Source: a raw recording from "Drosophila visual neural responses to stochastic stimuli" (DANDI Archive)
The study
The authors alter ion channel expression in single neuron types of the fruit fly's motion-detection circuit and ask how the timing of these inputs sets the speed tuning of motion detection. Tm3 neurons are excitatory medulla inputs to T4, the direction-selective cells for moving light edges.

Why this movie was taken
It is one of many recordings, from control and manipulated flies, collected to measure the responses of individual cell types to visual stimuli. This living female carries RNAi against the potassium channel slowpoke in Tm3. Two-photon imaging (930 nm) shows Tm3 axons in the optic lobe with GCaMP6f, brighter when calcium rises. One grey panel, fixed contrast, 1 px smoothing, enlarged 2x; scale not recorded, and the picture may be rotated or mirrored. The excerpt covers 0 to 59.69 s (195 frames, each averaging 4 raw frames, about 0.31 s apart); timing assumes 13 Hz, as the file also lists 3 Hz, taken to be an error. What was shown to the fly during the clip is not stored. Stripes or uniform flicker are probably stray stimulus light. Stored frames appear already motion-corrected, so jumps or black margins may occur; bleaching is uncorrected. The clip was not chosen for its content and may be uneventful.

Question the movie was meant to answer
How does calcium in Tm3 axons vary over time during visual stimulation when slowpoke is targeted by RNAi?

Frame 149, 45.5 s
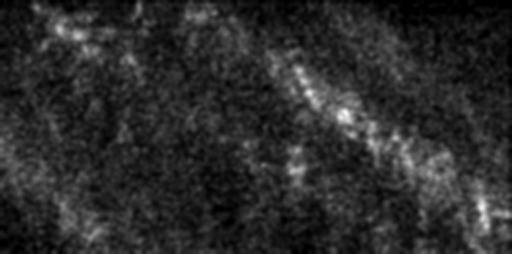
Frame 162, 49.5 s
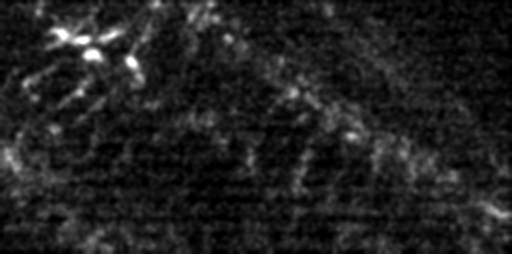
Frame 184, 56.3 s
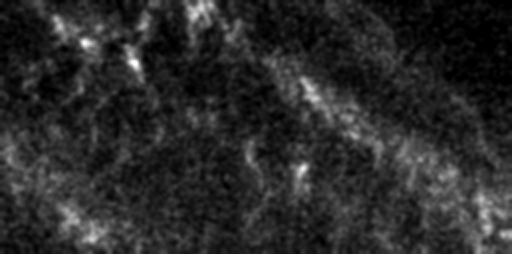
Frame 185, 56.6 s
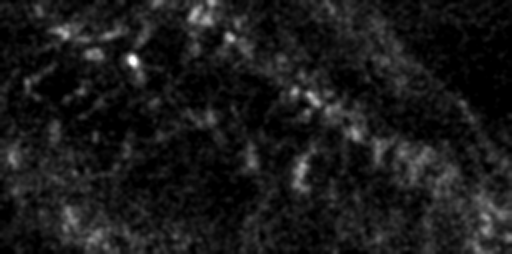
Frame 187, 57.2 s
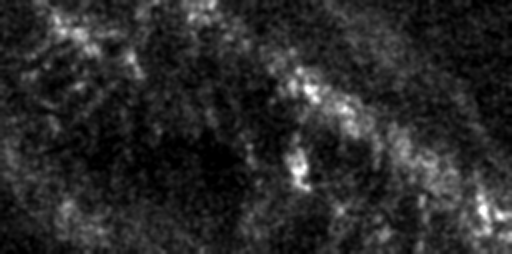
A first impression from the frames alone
Separate terminals surge as the row loses calcium, at some epoch ends but not others. Seen: as the stripes return at 48.6 s the terminals more than double by 49.2 s and stay strong at 49.5 s, while the row falls and the isolated bouton dims. Related splits occur near 19 and 59 s. No comparable surge is evident near 9, 29 or 39 s, although one hooked terminal stays relatively bright at 39.1 s. Slow clearance cannot explain a gain. At 46.8 and 49.5 s much the same fine neurites are crisp, so depth is similar. Inference: the terminals' columns may brighten when the moving picture is replaced by a constant screen, and the variability may depend on the last local luminance before the switch. They could also be a different Tm3 layer or the lobula output with different presynaptic control. A tilted focal plane could still favour the terminals over the row.

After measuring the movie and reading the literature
One patch flares once as the pattern stops
In a living fly's visual system, one patch of nerve endings brightened about 2.5-fold just after a light pattern probably stopped, at one of six such moments, while the neighbouring row went on to fade; the likeliest but untested reason is that this patch saw the screen step from dark to grey.

What cannot be tested comes first: the stimulus is not stored, no receptive fields were mapped, and there is no structural marker or depth stack. The cause below is therefore inferred.

Tm3 cells carry brightness increments to the fly's motion detectors. Here their calcium rises for about 5 s in each 10 s cycle and falls when faint stripes of stray light return.

One event is real. After the stripes return at 48.6 s, a compact group of terminals climbs from 120-137 to 339 units by 49.2 s and is still 280 at 49.5 s. The main row first rises a little and then falls. Terminals and row normally move together (r=0.87); these are the three most deviant frames of 195, at 5 to 7 standard deviations. The split between segments is 1.20 log2 units, against a maximum of 0.71 in 30 mid-stimulus windows. One contiguous patch gains.

The pattern is narrower than first described. Only 1 of 6 endings is strong. The event near 59 s (+64) barely exceeds the ending at 38.6 s (+55), where no surge was seen by eye; the one near 19 s is +95, and all these splits lie within the mid-stimulus range.

Focus wobbles in this film, but the surge spans sharp and blurred frames, and pattern-matched frames have terminal-to-row ratios near 0.6 against 1.4 and 1.65. The matches are moderate and come from times when the row is brighter, so depth is unlikely but not excluded. Averaging four raw frames cannot create a one-second local rise.

None of five other movies repeats a strong split. One other slowpoke-RNAi fly shows parts of its row staying or becoming bright after the stripes return, but this depends on the assumed switch time and is no more uneven than mid-stimulus. One control and two cacophony-RNAi flies show no gain at the fitted switch; one movie was unsuitable. No link to slowpoke can be drawn.

The likeliest cause is ordinary: columns whose patch of screen was dark see an increment when grey returns, and respond. The two lowest pre-switch levels precede the two largest gains, but an ending at 8.6 s does not fit, and low level followed by gain is as common in mid-stimulus. Positive luminance tuning of Tm3 is published (PMC8891015). The source paper could not be opened. What remains new is one offset event of unproven cause.

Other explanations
1. Focus or brain movement favouring the tilted left side, about 10% as sole cause. For: sharp and blurred frames alternate, and global registration shifts by 1-2 px near this event and about 3-5 px near 59 s. Against: the surge spans both kinds of frame; in the best pattern-matched frames the terminal/row ratio is 0.57 +/- 0.09 and 0.64 +/- 0.07 against 1.40 and 1.65 at frames 161-162. Limits: matches are moderate (r 0.4-0.6), and come from stimulus periods when the row is brighter, which lowers the ratio by itself.
2. Chance: a spontaneous, motor-related or late stimulus-driven event that happens to fall on the switch, about 12%. For: only one strong event of six. Against: it starts within 0.3 s of the stripe return.
3. Layer-specific or presynaptically controlled output, about 7%. For: the terminals are separate. Against: they follow the row at r=0.87 otherwise, and a fixed rule should act at every end.
4. Rebound or prolonged calcium from slowpoke loss, about 4%. For: gains at the fitted switch only in slowpoke flies. Against: 2 such flies and 1 control; underpowered.
5. Slow clearance, under 2%: cannot produce a rise from 120 to 339, though it may shape the tail.

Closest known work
Nearest: PMC8891015 (opened in passages). Recordings under binary white noise show Tm3 membrane potential positively correlated with luminance. Same: a local increment excites Tm3, which predicts a column-specific response to a dark-to-grey step. Differs: voltage in single cells, no slowpoke RNAi, no end-of-stimulus response in the passages read.
PMC8371135 (opened): Tm9 and Tm4 imaging; a 3 s grey screen before ternary noise; Tm9 responds more to grey-OFF than to ON-grey steps. Same: medulla cells respond to transitions involving grey. Differs: OFF pathway.
PMC5435463 (opened): L1 carries ON signals to T4 through Mi1 and Tm3. Differs: anatomy only.
PMC13211874 (opened): Mi1 calcium receptive fields from ternary noise bars. Differs: Mi1, not Tm3.
PMC11450186 (opened): luminance gain control in OFF-pathway Tm cells. Differs: nothing on Tm3 in the passages returned.
What is left as new: one unevenly timed offset event in slowpoke-RNAi Tm3 terminals, of unproven cause.

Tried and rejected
Slow clearance: rejected, the signal rises about 2.5-fold. Focus: not supported by matched frames, not excluded. Lateral drift: local shifts 2 px or less of the enlarged picture over frames 156-166. Display scaling: one fixed contrast, and linearised values agree. Stray light: background 57-81 over frames 159-165, no matching jump.
Data handling: averaging 4 raw frames can smear timing by about 0.3 s but cannot create a 1 s local rise; stored motion correction could alter sharpness and edges; the arbitrary 60 s excerpt limits the count to 6 ends and cuts off the tail of the 59 s event.
Pre-level as a predictor of gain: not distinguishable from regression to the mean. Companion events as equals of the main one: not supported. My earlier count of uneven endings in the second fly included a faint segment and depends on the assumed switch time. Stripe fits were weak in the control and rec_15982934 (-0.38, -0.35); the switch in rec_15982934 was set from its calcium cycle. A check failed on a library argument.

